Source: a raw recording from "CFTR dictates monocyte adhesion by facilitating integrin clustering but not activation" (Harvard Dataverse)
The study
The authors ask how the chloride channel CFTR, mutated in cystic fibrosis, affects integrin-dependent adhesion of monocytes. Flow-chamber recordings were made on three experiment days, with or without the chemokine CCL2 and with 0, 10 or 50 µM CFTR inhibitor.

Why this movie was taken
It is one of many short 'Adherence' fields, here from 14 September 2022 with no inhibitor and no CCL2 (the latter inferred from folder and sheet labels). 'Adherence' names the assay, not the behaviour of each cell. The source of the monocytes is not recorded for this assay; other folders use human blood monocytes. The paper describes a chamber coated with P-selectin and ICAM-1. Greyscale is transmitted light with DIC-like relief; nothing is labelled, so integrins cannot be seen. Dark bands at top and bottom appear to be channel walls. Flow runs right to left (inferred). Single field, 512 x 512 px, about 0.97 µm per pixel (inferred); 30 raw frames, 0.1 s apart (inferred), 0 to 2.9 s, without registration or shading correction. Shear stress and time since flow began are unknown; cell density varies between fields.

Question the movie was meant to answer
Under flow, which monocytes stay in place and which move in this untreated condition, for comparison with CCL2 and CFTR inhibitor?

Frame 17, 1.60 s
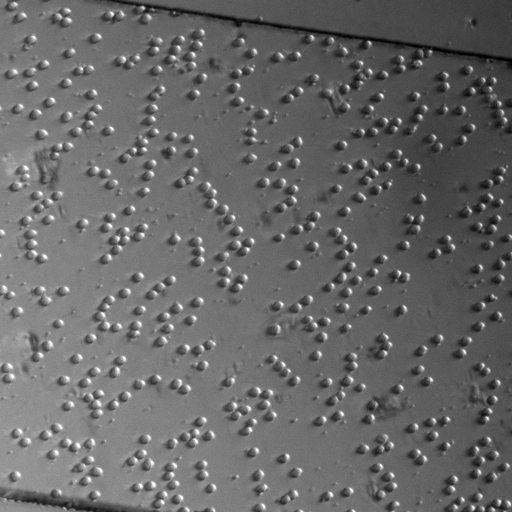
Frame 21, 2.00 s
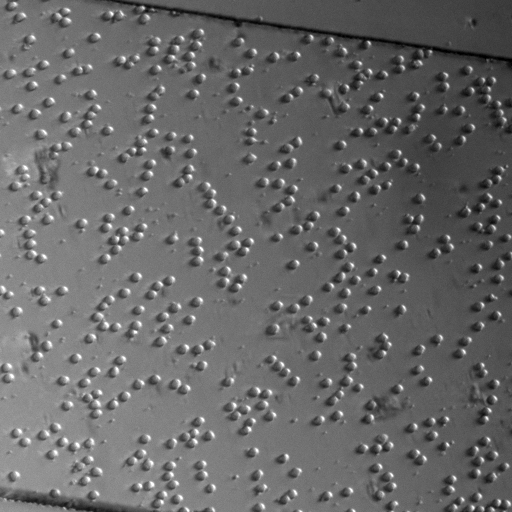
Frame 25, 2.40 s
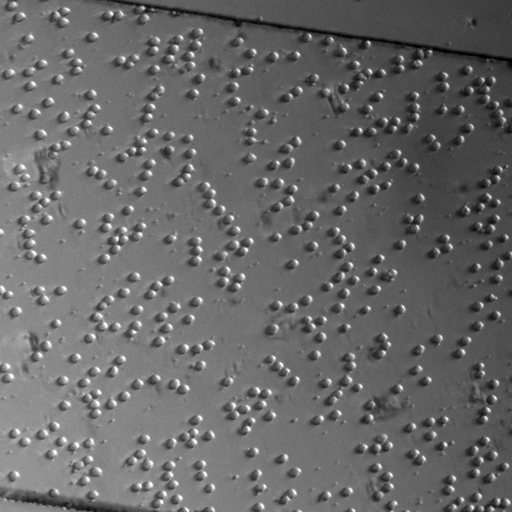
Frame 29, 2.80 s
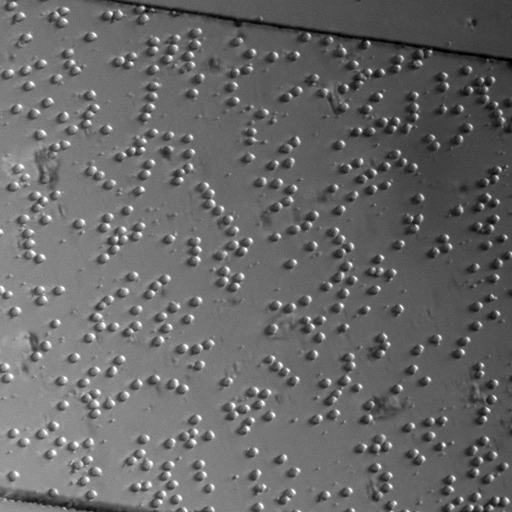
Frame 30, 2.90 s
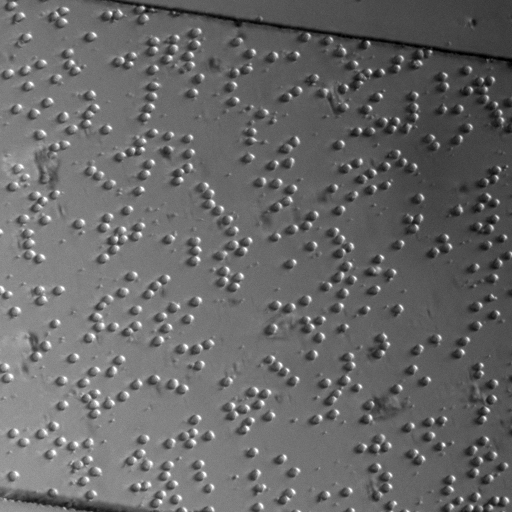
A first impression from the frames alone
Loosened monocytes pass over or around better-held neighbours and are slowed again. Seen: from 2.1 s several upstream cells blur or overlap a partner, appear on its other side within about 0.1 s, then stop within a cell diameter; the partners move little. One crosses in a step of about 15 µm at 2.3–2.4 s and blurs again at 2.9 s against the next cell. Known: leukocytes can tether to one another through L-selectin and PSGL-1, usually described as capture from flow. Inference: here already-captured cells may be handed from neighbour to neighbour, so clusters would act as leaky brakes. The mechanism is unknown; the wake of the neighbour or fresh floor bonds could do the same.

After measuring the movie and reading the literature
Rolling monocytes hop with or without touching neighbours
In three untreated flow-chamber recordings, 19 slowly rolling white blood cells hopped while touching a neighbour, a few of them past or over it, but 13 cells without a touching neighbour made hops of similar length and were also held again, 12 of them with no other cell within touching distance.

What could not be tested comes first: whether cells bind one another, whether the floor or a tether recatches them, and whether neighbours change the probability of recapture. Nothing is labelled, frames are 0.1 s apart, and cells lost beyond the linking distance are not counted.

The reader's observation is real. Most cells creep downstream at about 1.8 µm/s, and a few hop. In the clearest case a cell touching another loses contrast at frames 24-25, overlaps its partner in projection, and lies about 19 µm downstream in frame 26, while the partner, marked by an attached particle, shifts about 2 µm. The traveller slides on and blurs over a third cell. Four contact hops fall in frames 22-30; two fully reverse order and two are swings. Stage drift is negligible. Projection cannot tell over from around, and averaging within an exposure makes blur and double images even in isolated hops, but neither creates the lasting displacement.

Contact hops recur in two other untreated fields of the same day, 2 of 5 movies opened. Treated fields had too few contacts to judge.

The idea that neighbours do the recatching is not supported. Of 32 curated hops in three fields, 13 began without a touching neighbour and 12 of those also ended without one. Their median length was 10.0 px, against 9.4 px for 19 contact hops (p=0.85). This meets the reader's own refuting condition for distance; the samples are small and time is resolved only to a frame.

Several measurements go against a purely neighbour-free account. Hops were about twice as frequent in contact (p=0.03), and stratifying the counts by field leaves a ratio of 2.4 (p about 0.01). Fifteen of 19 contact hoppers stayed near the same partner; whether that exceeds chance depends on how blocked endpoints are treated (p=0.002 or 0.11). Non-hopping cells in contact crept about 10% slower in the pooled data (p=0.018), though medians per field differ by 0.5-6%. Contact hoppers were, if anything, faster afterwards (p=0.06). Curation was unblinded.

The best explanation, inferred, is stepwise rolling, with neighbours deflecting hops and perhaps promoting release. The nearest paper opened, PMC4928115, shows tether breaks followed by forward jumps in neutrophils on P-selectin. What remains new is small: hops past touching monocytes, and a tentative excess of hops in contact. The source paper's text could not be read.

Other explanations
1. Transient cell-cell bonds (for example L-selectin/PSGL-1) hand on or pivot the traveller: untested, about 20% as a contributor. For: 15 of 19 still near the same partner. Null from isolated hop vectors: 43% if overlapping endpoints are discarded (p=0.002), 60% if overlap is counted as blocked contact (p=0.11). The answer depends on that choice, and both p values treat the null as exact although it comes from 13 vectors.
2. Contact or collision promotes release (steric push, altered drag), about 45% as a contributor. For: the field-stratified ratio of 2.4. Against: same-viewer curation and crowding.
3. Wake or shielding by the neighbour (about 35% as a contributor). For: published reduced drag for touching cells. Against: hop length is similar, and contact hoppers were if anything faster afterwards (4.0 versus 3.2 µm/s, n=14 and 10, p=0.06).
4. Clusters as brakes. For: non-hopping cells creep at 1.84 versus 2.05 µm/s in contact versus separated (p=0.018; n=235, 349). Against: pooled over unequal fields; per-field median step speeds differ by only 0.5-6% (1.56/1.64, 2.17/2.18, 2.01/2.14). A small brake is not excluded.
5. Identity swaps, projection or exposure averaging. Two-dimensional projection cannot separate passing over from squeezing round, and exposure averaging produces blur and double images. Neither produces the lasting displacement. The frame 21-26 event has both cells followed, so a swap is unlikely. Stage drift or field defocus is excluded.

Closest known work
Nearest: PMC4928115 (opened, passages): neutrophils rolling on P-selectin have tethers 2-30 µm long; each break gives a forward microjump, and several within about 0.5 s a very large jump. Same: sudden hop during slow rolling. Differs: tethers visible; neighbours not addressed in the passages read. Left as new: only the description of hops past touching monocytes and the tentative excess of hops in contact.
PMC3281875 (opened, passages): moving tumour cells tend to be captured on the downstream side of an adherent neutrophil; drag is reduced for touching cells. Differs: arrival from flow, different cells.
PMC8230032 (opened, passages): review; tether breaks cause jumps of about 2 µm, slings stabilise rolling. Hops here are often larger.
PMC8113856 (opened, passages): neutrophil secondary capture through L-selectin and PSGL-1 by rolling or arrested cells. Differs: capture from the bloodstream.
PMC3392659 (opened, passages): L-selectin in secondary capture. PMC5820395 (opened, passages): L-selectin review, nothing closer.

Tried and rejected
Automatic steps at (386,38) and (401,41) in the main movie are wall misdetections; NA field 5 (397,494) and (403,501) are mislinks. Some real but poorly tracked contact events were also left out of the 19, including NA field 5 (405,262), seen crossing in a check, and main (205,445) and (100,463), with steps of 11 px or more; adding them would lengthen contact hops and raise their frequency. Blur as proof of climbing was rejected. My earlier suggestion that field differences explain the excess in contact was withdrawn after stratification. The lack of steps >4 px in the 50 µM field (0 in 3,806 cell-frames) was not pursued: one field, different relief and density. One viewer, unblinded; the 12.5 px cut was set after seeing data and some 'isolated' cells were only 13.7-15.4 px from a neighbour.

